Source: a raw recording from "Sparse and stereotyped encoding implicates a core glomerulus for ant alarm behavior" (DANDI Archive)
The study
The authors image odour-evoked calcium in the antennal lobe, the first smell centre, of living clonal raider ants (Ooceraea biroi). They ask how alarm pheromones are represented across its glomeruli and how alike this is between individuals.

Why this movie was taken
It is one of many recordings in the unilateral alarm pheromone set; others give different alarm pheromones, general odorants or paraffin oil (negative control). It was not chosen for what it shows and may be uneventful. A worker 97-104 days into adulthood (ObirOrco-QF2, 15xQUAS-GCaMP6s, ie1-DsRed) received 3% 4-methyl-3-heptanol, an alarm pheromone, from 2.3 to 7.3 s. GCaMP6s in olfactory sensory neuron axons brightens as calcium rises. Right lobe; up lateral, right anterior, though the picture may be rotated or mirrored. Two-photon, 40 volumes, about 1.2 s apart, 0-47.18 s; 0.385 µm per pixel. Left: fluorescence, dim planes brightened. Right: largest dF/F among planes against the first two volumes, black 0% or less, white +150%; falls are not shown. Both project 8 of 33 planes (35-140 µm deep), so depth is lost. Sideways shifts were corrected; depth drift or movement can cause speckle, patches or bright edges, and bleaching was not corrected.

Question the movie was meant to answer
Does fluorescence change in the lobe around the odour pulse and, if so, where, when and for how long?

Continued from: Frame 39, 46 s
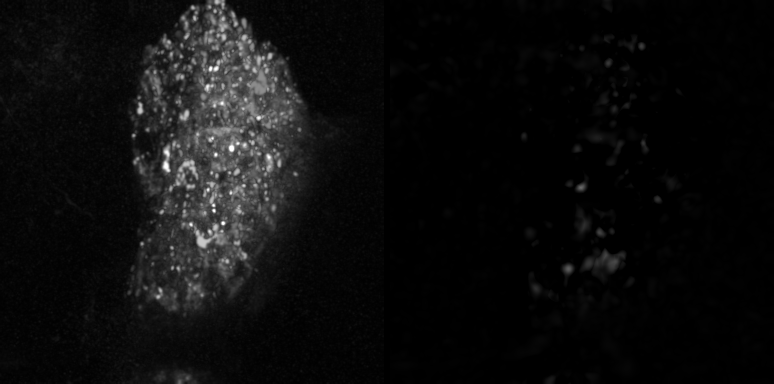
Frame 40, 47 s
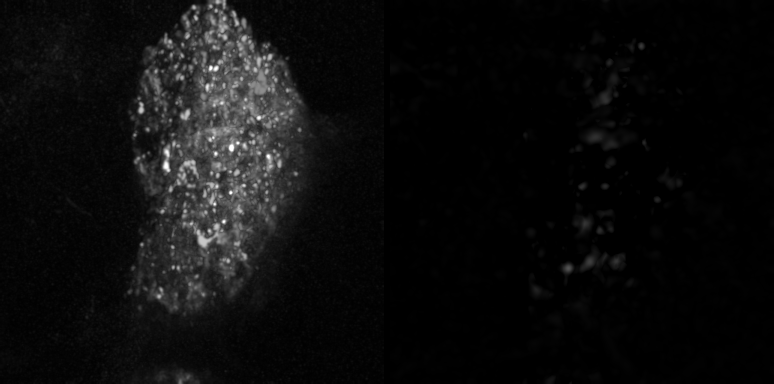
The sensory axons stay near their earlier depth in this last volume, still settling locally, with no sign of new odour-driven firing 40 s after the valve closed. The V-shaped strand keeps its second arm and the small lower-lobe spot stays compact, but its larger neighbour breaks into separate pieces. One mid-lobe spot weakens as another appears beside it, probably different varicosities entering the sampled planes. The glow below the curved boundary brightens again as a broad band, so its failure to recover at 46 s was only a delay of one volume, which weakens my suggestion of fading calcium. A soft patch also appears above it.

The anterior-edge site is now down to about an eighth of its peak and the medial-end site is back to rest. Both rose from nothing at 7 to 8 s, and both fell away while the rest of the lobe jumped to and fro, so they are probably two glomeruli driven by 4-methyl-3-heptanol. Another recording of this ant with the same odour raises the same two places over nearly the same time course. Movement, or the unprojected planes, could still hide other weak responses.

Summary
Olfactory sensory neurons carry odour signals from the antenna into the antennal lobe, where axons sharing a receptor generally converge on one glomerulus. Spiking lets calcium into their terminals, drives transmitter release and brightens GCaMP6s. Here 4-methyl-3-heptanol, given from 2.3 to 7.3 s, probably recruited only two clear sites. One at the anterior edge rose from 7 s, held a plateau nearly half above rest at 12-21 s, fell to half by about 30 s and was almost gone at 47 s. A more diffuse one at the medial end rose from 8 s, peaked at 12 s, halved by about 21 s and was gone by about 40 s.

Displacement of the lobe produced most other changes. Flecks spread together at 22-23, 25, 29-31, 34, 36, 39, 41 and 45 s, mostly clearing between, while fibres and puncta were exchanged in step. The lobe also drifted slowly, so later returns matched its 0 s appearance less well.

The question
Yes: fluorescence probably changed in response to the odour, sparsely, late and for tens of seconds. Both sites began about 5-6 s after the valve opened and were strong at 8 and 12 s, when the lobe best matched its resting position. In a second recording of this ant with the same odour, the same two places followed nearly the same time course, although the lobe moved differently; isopropanol in this ant did not reproduce them. Other recordings of the set also have candidate responses starting late, so slow vapour delivery probably explains the lag. A smaller patch near the edge site may be a brief third response. Movement, bleaching, a two-volume baseline and 25 unprojected planes could hide others, and this ant's paraffin oil trial was not available.

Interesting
1. Two glomeruli respond to one alarm compound, one fading faster than the other. This compound attracts raider ants before they move away (PMC9941220). Lingering odour, continued firing or slow calcium clearance could each prolong the signal, and fly receptor axons can also respond for longer than the odour (PMC5960692). Measuring vapour at the antenna and recording from sensilla would separate these.

2. The lobe seems to switch between two positions, often every one or two volumes after 33 s. Muscle, gut or haemolymph pumping could move it. I am fairly confident of movement, not its cause. Imaging a calcium-insensitive marker alongside video of the body would test this.

3. The curved mid-lobe boundary, with a glow below it from about 21 s, may divide groups of glomeruli supplied by different axon bundles. I doubt the glow is calcium, because it follows position and drift. A full-depth stack with synaptic staining would map the boundary, and motion-corrected repeats with odour and oil would test the glow.

